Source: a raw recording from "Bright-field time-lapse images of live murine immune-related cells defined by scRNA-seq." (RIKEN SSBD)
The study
Single live mouse cells were filmed without labels, then isolated by an automated cell picker and profiled by single-cell RNA sequencing, which gave each cell its type. One set covers three cell lines (T cell, leukemia, hematopoietic progenitor), apparently imaged as a mixture (inferred from the file name); another covers primary CD4+ T, CD8+ T and B cells.

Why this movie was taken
It is one of many recordings in a collection pairing live-cell images with a sequencing-defined type, not chosen for any event. This cell was assigned to the T cell line. No treatment, stimulus or control is recorded; medium, temperature and substrate are unknown. Bright field, Nikon Ti2-E, 20x objective, one focal plane; grey levels are optical contrast and depend on focus, not a reporter. 30 frames, 1 min apart, 0 to 29 min. The field is 32 x 32 µm, enlarged 4x from 100 x 100 pixels (0.08 µm per pixel as shown), so fine detail is limited. Contrast is fixed; no frames were dropped or averaged. The crop appears re-centred on the cell in each frame (inferred), so travel cannot be measured and surrounding objects may shift. Any other cell in view is of unknown type.

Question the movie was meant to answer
What do the outline, surface and internal texture of this cell look like, and do they change, if at all, over 29 min?

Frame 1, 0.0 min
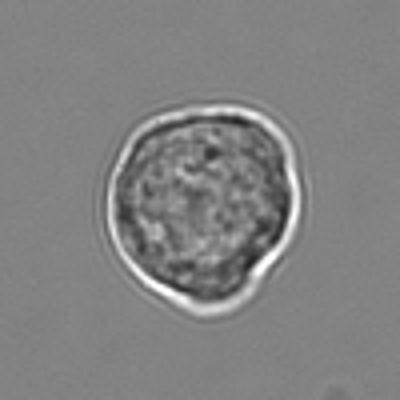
This is a single mouse cell, assigned to the T cell line by its later transcriptome, and it is intact, rounded and slightly polarised in outline. It measures roughly 14 to 16 µm across, well above the 6 to 8 µm typical of resting primary T cells and in keeping with a growing, cycling line. In lymphocytes generally, a large nucleus fills most of the cell, leaving a thin rim of cytoplasm with mitochondria and vesicles. Beneath the membrane, an actomyosin cortex sets the shape: even tension rounds the cell, while local weakening or actin polymerisation lets the surface bulge.

Here the margin is smooth and continuous, which argues against lysis, but one broad lobe protrudes beside a shallow indentation. The lobe contains granular cytoplasm, so it is not a clear, freshly inflated bleb; it could be a blunt protrusion, a uropod-like rear or a relaxing bulge, and one frame cannot decide. A mottled central region, partly bounded by a darker curved band, is probably the nucleus with its surrounding cytoplasm. The small dark spot could be a granule, vesicle or lipid droplet, since its contrast depends on focus.

With no stimulus recorded, the movie probes spontaneous behaviour: whether the cortex remodels this lobe, and whether the interior rearranges, over 29 min.

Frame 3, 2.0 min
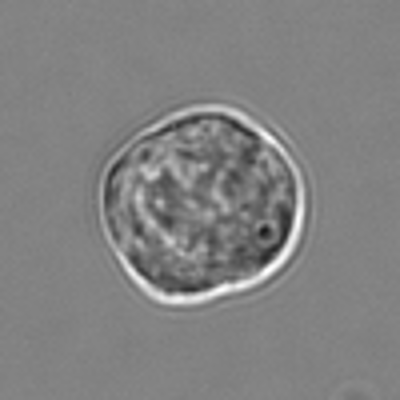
The cell is remodelling its cortex within minutes: the lobe flattens by 1 min, and by 2 min the cell is rounder, about 16 µm across both ways, with only a shallow dent left. Lobe and dent also shift together around the margin, and a blunt corner appears on the opposite side at 1 min and broadens. With little change in apparent size, this looks like redistribution of cytoplasm rather than swelling, probably as actomyosin tension changes locally. Partial rolling of a loosely attached cell could also move these features. Such quick relaxation makes a stable uropod less likely.

The interior changes as well. The dark spot persists for 1 min, then is lost from its place, while a sharp ringed one lies near the margin by the dent. This may be a second vesicle or droplet, faintly present there at 1 min, entering focus; a single granule would have had to cross nearly 8 µm in a minute. A curved band now crosses the interior, possibly the nuclear edge or a fold, though a focus change could reveal it too.

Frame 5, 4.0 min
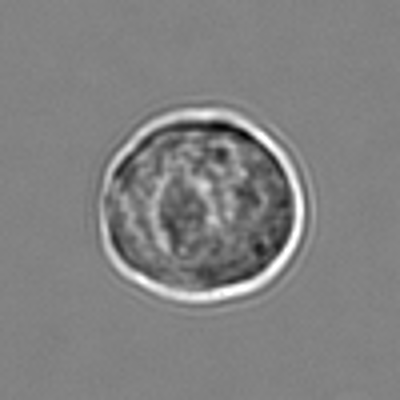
The cell keeps rounding up: the remaining dent fades through 3 min and is almost gone by 4 min, when the blunt corners have also softened and the outline is a smooth oval of about 16 by 15 µm. A cortex evening out its tension would do this, and it weakens the idea of simple rolling, which would carry the dent around the margin rather than erase it, unless it turned out of view. The thicker edge contrast suggests a shift in focus or cell height, so the small drop in one diameter need not mean volume loss.

Two dark bodies, probably vesicles or lipid droplets, are now visible together on different sides of the cell, the one near the old dent fading at 3 min and darkening again at 4 min. This supports separate bodies moving through focus rather than one fast granule.

Two curved bands now enclose a lens-shaped area about 4 by 7 µm. It is small for a whole lymphoid nucleus in a cell this size, so it may be a nuclear lobe or fold.

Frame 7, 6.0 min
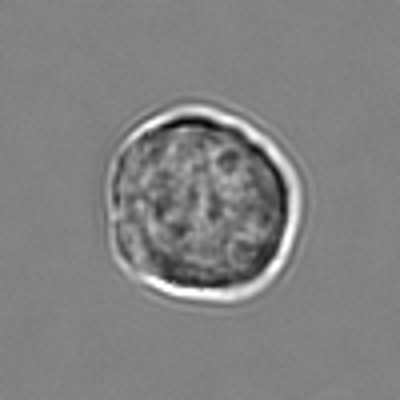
The cell does not settle into the smooth oval; its cortex reshapes again. By 5 min a broad, shallow bulge rises on one side, with a notch at its shoulder, and by 6 min that notch has evened out, leaving a faceted outline with several blunt corners. The long axis shortens by about 1 µm, to roughly 15 to 16 µm both ways, so the rounding at 4 min was a passing phase rather than an endpoint. Actomyosin tension that varies locally could drive this, although tumbling would also change the profile. The bulge contains cytoplasmic texture and the edge stays continuous, with no sign of lysis.

The bands around the lens-shaped area are distorted at 5 min and no longer enclose it at 6 min, when mottled texture fills the centre. This fits a nuclear fold or lobe turning or leaving focus better than a fixed boundary. The upper dark body stays in about the same region but elongates, then becomes a paler ring, probably a vesicle or droplet shifting in focus, perhaps beside a second.

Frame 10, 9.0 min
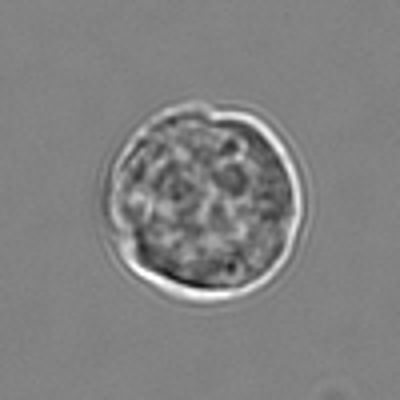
The cell keeps remodelling its cortex without net growth. Its faceted corners smooth through 7 and 8 min, then by 9 min one flank forms a broad, shallow bulge with a small step in the membrane at each end. The diameter stays near 15 to 16 µm. Such shoulders could mark where a weaker or expanding stretch of cortex meets a more tensed one, but overlapping folds of a slightly turned cell would look similar. The bulge contains granular cytoplasm and its edge is unbroken, so it is not a clear, newly inflated bleb and gives no sign of lysis.

Inside, a round body about 2 to 3 µm across becomes distinct at 9 min, below the small upper dark body. It is possibly a nucleolus or a vacuole. Because the cell edge thins and the texture coarsens at the same time, a change in focal level may have revealed it. The lower small body, ringed at 7 min, is probably one persistent vesicle or droplet: it keeps about 5.5 µm from the cell centre but travels roughly 2 µm around the margin between 6 and 9 min, continuing the direction it took since 2 min. A slow turning of the contents, or of the whole loosely attached cell, could carry it.

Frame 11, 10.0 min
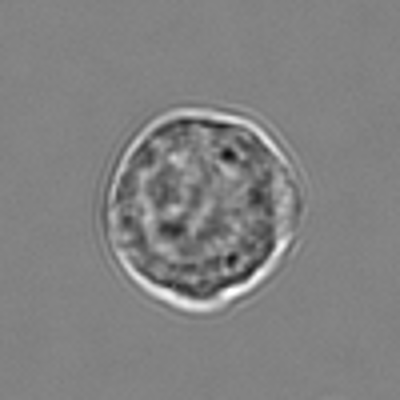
The cell shifts its site of surface activity to the opposite flank within a minute. The stepped bulge at 9 min has smoothed into an even margin, while a shallow, pale cap about 6 µm long and up to 2 µm deep now lies across the cell. This cap holds little granular material and is set off from the darker cytoplasm, unlike the earlier bulges. It could be a low bleb, with membrane lifted off the cortex and filled with fluid, or a thin actin-driven protrusion; one frame cannot decide. A separate, blunt bump has formed at the lower margin, but its dark texture suggests displaced cytoplasm. The edge stays continuous.

The two small dark bodies keep nearly the same places, shifting by less than about 1 µm, so in-plane rotation does not explain the bulge's switch of side, which favours local cortical remodelling. The larger round body is no longer distinct, so it was probably focus-dependent or moved out of plane; a nucleolus or vacuole remains unproven.

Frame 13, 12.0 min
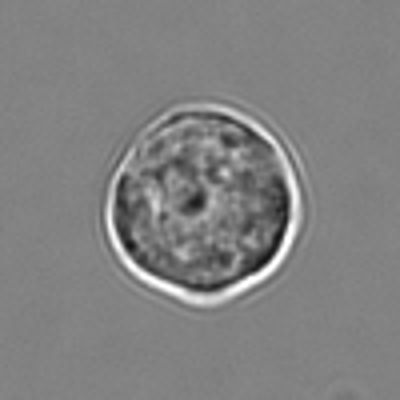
The cell loses one surface bulge while reshaping another, so its cortex acts locally. The pale cap on the flank is replaced at 11 min by a smaller patch about 3.5 µm further up the margin, and both are essentially gone by 12 min, leaving a smooth edge. Either one low bleb was drawn back as a rebuilt actomyosin cortex contracted, or a second opened beside the first. In other T cells a whole bleb cycle takes under a minute (PMC7028084), so frames a minute apart cannot tell these apart, and a brief actin-driven protrusion remains possible. The lower bump sharpens at 11 min, with a step at its shoulder, then relaxes to a blunt corner. It stays in place while the cap disappears, which argues against simple in-plane rotation. The diameter holds at about 15 to 16 µm, with no sign of lysis.

Inside, a pale line briefly separates two rounded areas at 11 min, perhaps a nuclear fold, but it is lost by 12 min. A dark body nearly 2 µm across then stands out centrally, possibly a nucleolus or granule coming into focus, as both smaller bodies fade.

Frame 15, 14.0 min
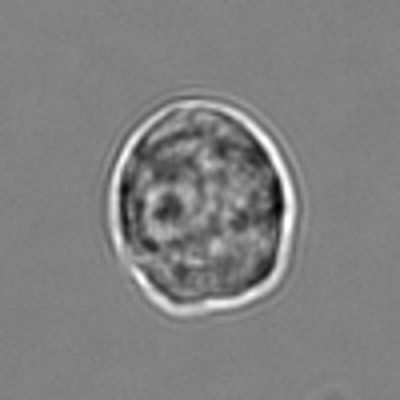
The cell lengthens into an egg shape as its cortex pushes out a broad lower end and narrows the flanks. The blunt corner is gone by 13 min, while membrane steps appear at two places on one flank. By 14 min the upper step has smoothed, and the lower one is a notch beside a blunt, flat-ended bulge. The cell now measures about 17 by 15 µm with a similar projected area, so redistribution of contents is likelier than swelling. Locally stronger actomyosin tension at the notch could squeeze granular cytoplasm into the bulge. A one-sided notch is not evidence of a division furrow, and tilting of the cell may contribute.

The central dark body persists through all three frames, so it is probably a real structure. It shifts about 2 µm toward the notched flank and gains a pale surround. A nucleolus in paler nucleoplasm would fit, but so would a granule or vacuole. Its shift, amid general reshuffling of texture, suggests that the interior moves or turns as the cell deforms.

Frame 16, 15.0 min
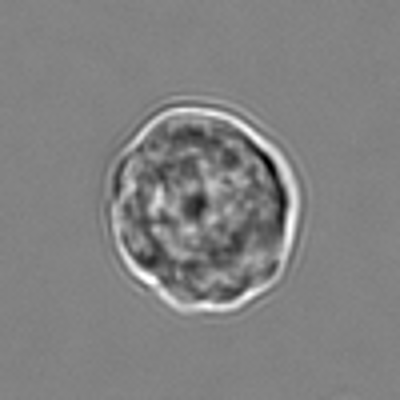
The cell keeps its lengthened shape only partly, as its cortex redraws the outline again. The notch on the lower flank is now a shallower step, about 2 to 3 µm further toward the lower end, leaving a narrower, blunt lobe below it. Shallow dents also appear on both upper flanks and set off a broad upper cap. The long axis shortens slightly to about 16 to 16.5 µm while the width hardly changes, so contents are probably being redistributed. Several small indentations at once fit patchy actomyosin tension better than a single constriction. The notch may have travelled, or one may have relaxed as another formed; slight rolling could contribute. The edge remains unbroken.

The dark body persists but moves about 2 µm back toward the centre, reversing its earlier shift, which suggests that the interior sways as the cell deforms. Its pale surround breaks into patches, so that halo was probably partly focus-dependent and is weak support for a nucleolus in paler nucleoplasm.

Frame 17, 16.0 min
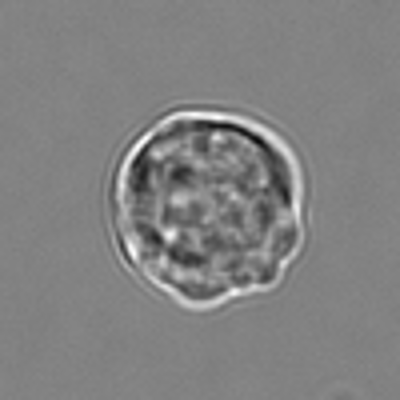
The cell now concentrates its surface activity in one sector. Three small lobes, each about 3 to 5 µm wide and 1 µm or so high, have formed along the lower end and adjoining flank, while the dents on the upper flanks and the step on the opposite lower flank have smoothed. Overall size is nearly unchanged at about 15 by 16 µm. Neighbouring weak patches of cortex giving way between tensed ones would produce this scalloping, as would folds of slack membrane. The lobes hold granular cytoplasm, and a pale curved boundary separates the flank lobe from the main body, possibly a cortical remnant or the nuclear edge. Clustered lobes can also occur in apoptosis, but earlier bulges here were reversible and the edge is unbroken, so that remains unsupported.

The central dark body has left its place; a crescent-shaped dark patch nearly 3 µm away may be the same structure or another entering focus. This weakens the case for tracking it as one nucleolus.

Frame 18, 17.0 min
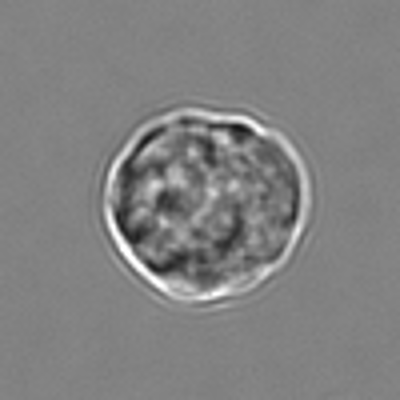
The cell smooths out its cluster of lobes within a minute, so the scalloped sector was another transient state. The three lobes at the lower end and adjoining flank are replaced by a nearly even margin with a thin, pale strip, bounded inside by a faint second line. A contracting actomyosin cortex could have drawn the lobes in, leaving a residual membrane fold or low bleb there, although tilting of the cell could also hide them. Their disappearance, with an unbroken edge, further weakens the apoptosis reading.

Meanwhile the opposite side becomes uneven, with a shallow dip at the top and a small step on the upper flank. The cell widens to about 16.5 µm and shortens to about 15.5 µm, with similar projected area, so contents are probably redistributed rather than gained.

The interior is rearranged too: a dark curved patch about 3 µm long lies near the centre and another near the lower margin. Either could be the earlier crescent, so identity cannot be followed.

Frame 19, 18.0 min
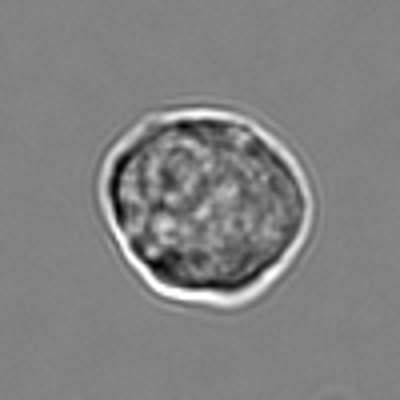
The cell clears the lower-end fold and moves its surface irregularity elsewhere, continuing the minute-scale turnover of its cortex. The thin pale strip is gone, replaced by one continuous edge with a shallow concavity beside a blunt corner, so the strip was short-lived, as a relaxing membrane fold or retracted low bleb would be. The dip at the top and the step on the upper flank have also evened out, while a small, pale shoulder about 3 to 4 µm long now lifts on the opposite upper flank. Patchy actomyosin tension fits this faceted shape; slight tilting could contribute.

The outline measures about 17 by 16 µm, but the edge contrast is thicker, so a shift in focus or cell height could account for the apparent gain, and swelling is not shown.

Inside, the central dark curved patch is no longer visible, while the one near the lower margin probably persists. Faint concentric arcs enclose a rounded area about 3 µm across in the upper interior, perhaps a nuclear fold or vacuole, possibly revealed by the same focus change.

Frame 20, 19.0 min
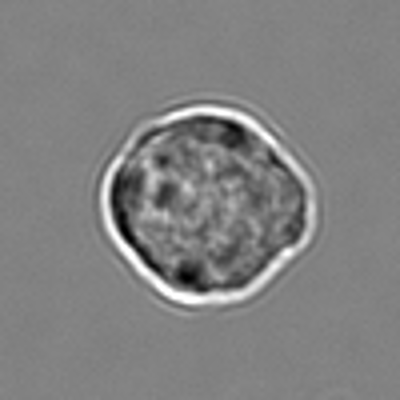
The cell moves its main surface irregularity again: the flank that was a smooth curve at 18 min now carries a blunt, granular bulge about 6 µm wide, ending below in a sharp membrane notch. Contents pushed toward a less tensed stretch of cortex would give this form, though a fold turning into profile would too. The pale shoulder on the opposite upper flank has sunk to a slight dip with a faint edge, as a retracting low bleb or relaxing fold might. Overall size stays about 17 by 16 µm and the margin is continuous, so neither swelling nor lysis is evident.

Inside, the concentric arcs are gone, which makes a stable vacuole or nuclear boundary less likely there. Two dark bodies, roughly 1 and 2 µm across, now stand out nearby, possibly granules or nucleoli. A compact dark body near the lower margin may be the earlier patch shifted about 2 µm, but focus changes leave its identity uncertain.

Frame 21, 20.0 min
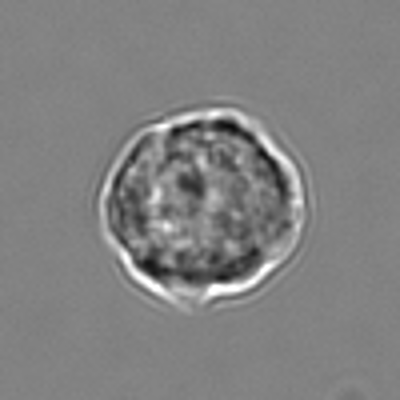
The cell now pushes out a small pointed projection at its lower end, where the margin was smooth a minute ago. It is about 3 to 4 µm wide at the base and 1 to 2 µm high, pale and nearly free of granules, with dark cytoplasm held back behind it. Exclusion of organelles fits either an actin-rich protrusion or a low bleb. The tapered tip favours actin or a membrane fold or tether pulled at one point, since pressure alone usually inflates a rounded bleb.

Meanwhile the granular flank bulge has drawn in by nearly 1 µm, leaving a thin clear strip above its notch, so protrusion and retraction again occur together at separate sites. On the other side, a short pale streak runs inward from a slight corner in the upper margin, probably a membrane fold beginning to form there. Overall size is about 16 µm both ways, without evidence of swelling or lysis.

Inside, one dark body about 2 µm across lies nearer the centre, possibly the larger of the earlier pair displaced about 2 µm. The compact lower body has given way to a dark band, but the thinner edge contrast suggests a focus change, so neither identity is secure.

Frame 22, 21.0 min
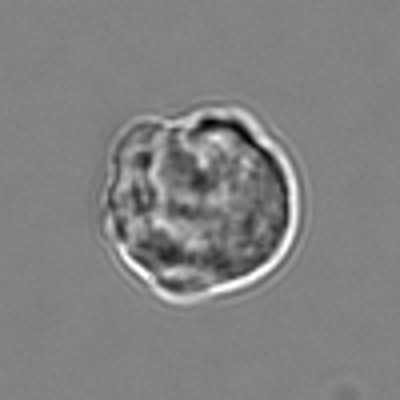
The cell now concentrates its remodelling on one flank. That side, nearly even at 20 min, becomes a scalloped strip about 4 µm wide and 10 µm long. A pale crease bounds it inside, running down from a new notch at the top; at 20 min only a short streak lay there, so the fold has lengthened over at least two frames rather than appearing at once. The strip's weak edge contrast suggests that it is thinner than the main body, as a lobe or ruffled membrane would be. Its dark bodies show that it holds cytoplasm, so it is not a clear bleb. The crease is probably a cortical or membrane fold, since it starts at the surface, though the nuclear edge could form its deeper part.

The pointed projection has become a blunt lobe about 4 to 5 µm wide with darker contents behind a pale band. This weakens the tether reading at 20 min and fits a low bleb or protrusion that cytoplasm is entering. The opposite flank's bulge and notch have smoothed, and the cell narrows to about 15 µm, with no sign of lysis.

A central dark body lies within about 1 µm of its previous place, so it is probably the same structure.

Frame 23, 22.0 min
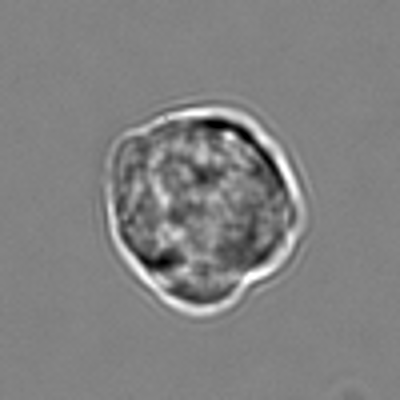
The cell keeps enlarging its lower lobe while calming the scalloped flank. The lobe is now about 6 µm wide and 2 µm deep, rounded, with textured contents and a sharp new notch on the side that was smooth at 21 min. Growth over three successive frames, from pointed tip to broad dome, fits cytoplasm entering a patch of weaker cortex, with tension probably higher at the notch, though an actin-driven lobe or slight rolling remains possible.

On the scalloped flank the margin has evened out and its upper notch is a shallow step, but parts of the pale crease inside persist. That suggests an internal boundary or fold that can outlast the surface ruffling. A small clear cap about 2 to 3 µm long has lifted at the opposite flank, with a faint inner line, as a low bleb would show.

The central dark body has hardly moved, supporting its identity and arguing against large in-plane rotation. The cell is about 16 by 16.5 µm, but its edge contrast has changed, so swelling is not shown.

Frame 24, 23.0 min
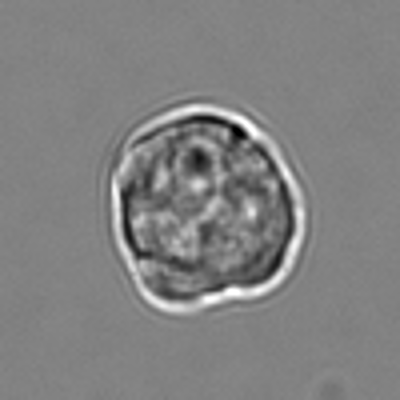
The cell stops building its lower lobe outward and spreads the bulge along the lower end instead. The lobe shifts about 2 µm along the margin. Its sharp notch becomes a shallow dent as the neighbouring margin bulges out, so the step is evened without the lobe simply withdrawing. A thin dark line about 5 µm long now crosses the lobe's base, where a dark patch lay before. It could be a remnant of old cortex, which in blebbing Dictyostelium is left behind and then degraded (PMC12699424), or a fold or nuclear edge. Textured cytoplasm on both sides shows the lobe is filled.

The clear cap on one flank has gone within a minute, as a retracted low bleb would. The opposite, formerly scalloped flank has drawn in by about 0.5 µm, its pale crease lost, leaving a slight dip. The edge remains unbroken.

A round dark body about 2 µm across, with a pale rim, is now distinct in the upper interior. It lies about 1.5 µm further from the cell centre than the central dark body of 20 to 22 min, which has left its place, so it is probably that body moved outward and sharpened by focus; nucleolus, granule and vacuole all remain possible.

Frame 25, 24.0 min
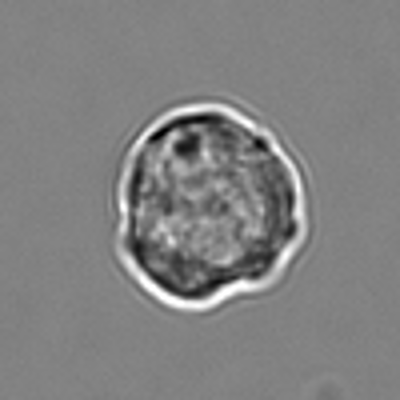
The cell re-tensions its cortex around the lower lobe, which stays out rather than withdrawing. The dent beside the lobe deepens again to nearly 1 µm, a new shallow notch appears on the flank above its other side, and the neighbouring lower flank juts into a blunt corner. Stronger actomyosin contraction at the two indentations, with cytoplasm held between them, would give this outline. The dip on the upper flank meanwhile fills to a smooth curve. Overall size holds at about 15 by 16.5 µm with an unbroken edge.

The dark line across the lobe's base breaks into patches within a minute. A dissolving cortical remnant could do this, but so could a fold leaving focus.

The upper dark body probably persists, shifted about 1.5 µm toward the margin and without its even pale rim. A dark spot under the opposite upper step shifts about 2 µm the other way around the cell, so simple in-plane rotation does not explain both. Curved bands now line one flank outside the mottled centre, possibly cytoplasm around the nucleus or membrane folds.

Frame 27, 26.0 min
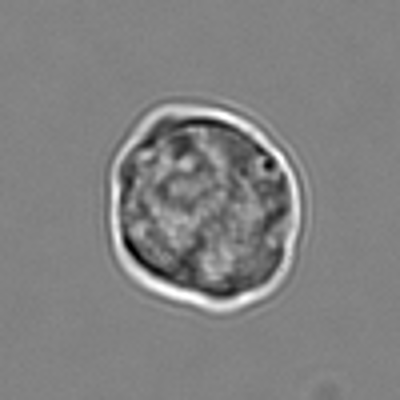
The cell ends its lower lobe by 25 min, merging it into a broad, even lower end as the dents beside it fill. The lobe was visible from 20 to 24 min, outlasting most other bulges here, yet it too was transient. New membrane steps appear on the flanks at 25 min, then mostly smooth by 26 min, leaving a blunt lower point, a shallow dent above it on one flank and an upper corner containing a small, less granular wedge. Patchy actomyosin tension and slack membrane would give this turnover; tilting may contribute. Size holds at about 15 by 16.5 µm, with an unbroken edge.

The contents turn slowly: the interior texture rotates by roughly 10° in two minutes. The dark spot near the opposite upper flank moves in the same direction, nearly 2 µm along the margin, and now stands clear of it with a pale rim, as a vesicle or lipid droplet would. The upper dark body keeps its place within about 0.5 µm but fades by 26 min, probably through focus. Its smaller shift means that in-plane rotation alone does not fit; rolling about a tilted axis or flow of the contents could.

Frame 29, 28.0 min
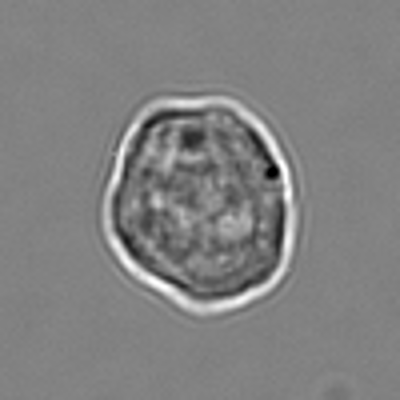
The cell lengthens slightly as its cortex pushes out both ends, reaching about 17 by 15 µm by 27 min and holding there at 28 min. At 27 min a pale shoulder with little granular content lifts at the upper end, bounded inside by a darker line, while the dent beside the lower point sharpens to a step. By 28 min fine texture fills the shoulder, the lower step relaxes, and the upper end is blunt with a slight central dip. Patchy actomyosin tension, with cytoplasm probably entering a low bleb or protrusion, fits this sequence. The thicker edge and finer texture at 28 min suggest a focus or height change, so volume gain is not shown.

The contents go on turning in the same direction, now nearly as a unit: texture, upper dark body and flank spot each move about 10° around the centre between 26 and 28 min, so slow rolling of the cell or rotation of its interior is likely here. The upper body sharpens again within about 1 µm of its place, supporting focus as the cause of its fading at 26 min. The spot is crescent-like in a pale ring at 27 min, then round and dark against the margin, as a refractile vesicle or lipid droplet would look when crossing focus.

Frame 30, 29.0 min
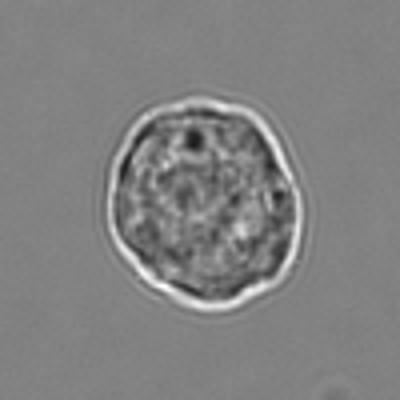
The cell is still reshaping its cortex in the last minute, with no net growth: it measures about 17 by 15.5 µm. The dip at the upper end becomes a low dome with a faint pale line beneath, and the step on one upper flank fills. The opposite flank bulges below a slight concavity, and a new dent sets off the lower point. Simultaneous filling and indentation at separate sites again fits patchy actomyosin tension, with slight tilting possible.

The upper dark body stays within about 0.3 µm but looks more compact, so it is probably one structure, still unidentified. The flank spot apparently shifts about 2 µm along the margin and weakens beside a pale streak, as a vesicle or droplet moving through focus might. These unequal shifts argue against rigid in-plane rotation.

Over 29 min this cell shows reversible, minute-scale surface remodelling around a roughly constant size, without visible division or lysis; its cause remains untested.

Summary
This T-line cell behaves as a rounded, weakly attached or suspended lymphoid cell whose surface is rarely at rest. In such cells generally, an actomyosin cortex resists internal pressure; where it weakens, or where actin polymerises, the surface bulges, and renewed contraction draws it back. The movie fits that cycle, though no cytoskeletal molecule was imaged.

The lobe at 0 min flattens by 1 min and the cell approaches a smooth oval at 4 min, then bulges again by 5 min. A pale, granule-poor cap present at 10 min is gone by 12 min. The cell lengthens at 14 min, forms three small lobes at 16 min and loses them by 17 min. A pointed projection at 20 min becomes a filled lobe by 22 min and merges into the lower end by 25 min, while a fold and scalloped strip come and go on one flank (20 to 23 min). The cell lengthens slightly again at 27 to 29 min. It stays about 15 to 17 µm across, its projected area within about 5% of the mean where the outline could be traced reliably, with no visible division or lysis. At times its contents turn slowly in one direction (1 to 9 and 24 to 28 min).

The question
The movie answers clearly for the outline and partly for surface and interior. The outline is rounded but changes repeatedly: it is lobed at 0 min, nearly smooth at 4 min, scalloped at 16 min and notched at 22 and 29 min. The surface carries shallow bulges, dents and occasional pale caps (10, 22 min), most lasting one to a few minutes, with a continuous edge throughout. The interior is mottled and granular, with a few dark bodies and curved bands that rearrange between frames. Focus or cell height also varies, so the nucleus and organelles cannot be identified securely, and one plane cannot exclude tilting. Imaging alone does not make the outline change: another T-line cell in the collection stayed smooth and round for its 30 frames, while a third deformed more strongly than this one. Surface activity therefore varies between cells of the line.

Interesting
1. The contents turn in one direction at about 5 to 10° per minute. A lower spot kept its distance from the centre while moving some 50° from 1 to 9 min, and a flank spot moved about 60° the same way from 23 to 29 min; upper bodies moved less. Slow rolling about a tilted axis or internal flow could do this. Confidence is moderate for the turn, low for the cause. The turn also weakens a fixed polarity site: lobes recur at the lower end with a dent on the same side (0, 22, 29 min), but the margin fluctuates almost as much elsewhere. Test with z-stacks, a DNA dye and surface beads.

2. Some protrusions start poor in granules (10, 20 min), and the second fills by 22 min. They could be low blebs or actin-driven protrusions. T-cell blebs in other work complete in under a minute (PMC7028084), so brief caps fit but the lobe of 20 to 24 min lasted longer, and separate blebs could be merged at this frame rate. Confidence is moderate that both occurred, low on mechanism. Test with membrane and F-actin markers imaged every few seconds, comparing myosin inhibition with Arp2/3 inhibition.

3. One dark body probably persists from 20 to 29 min, moving from under 2 µm to about 5 µm from the centre by 24 min and then staying near the upper margin. Confidence is moderate for persistence from 23 min, lower before, and low for identity. Test with nucleolar, lipid-droplet and lysosome dyes.

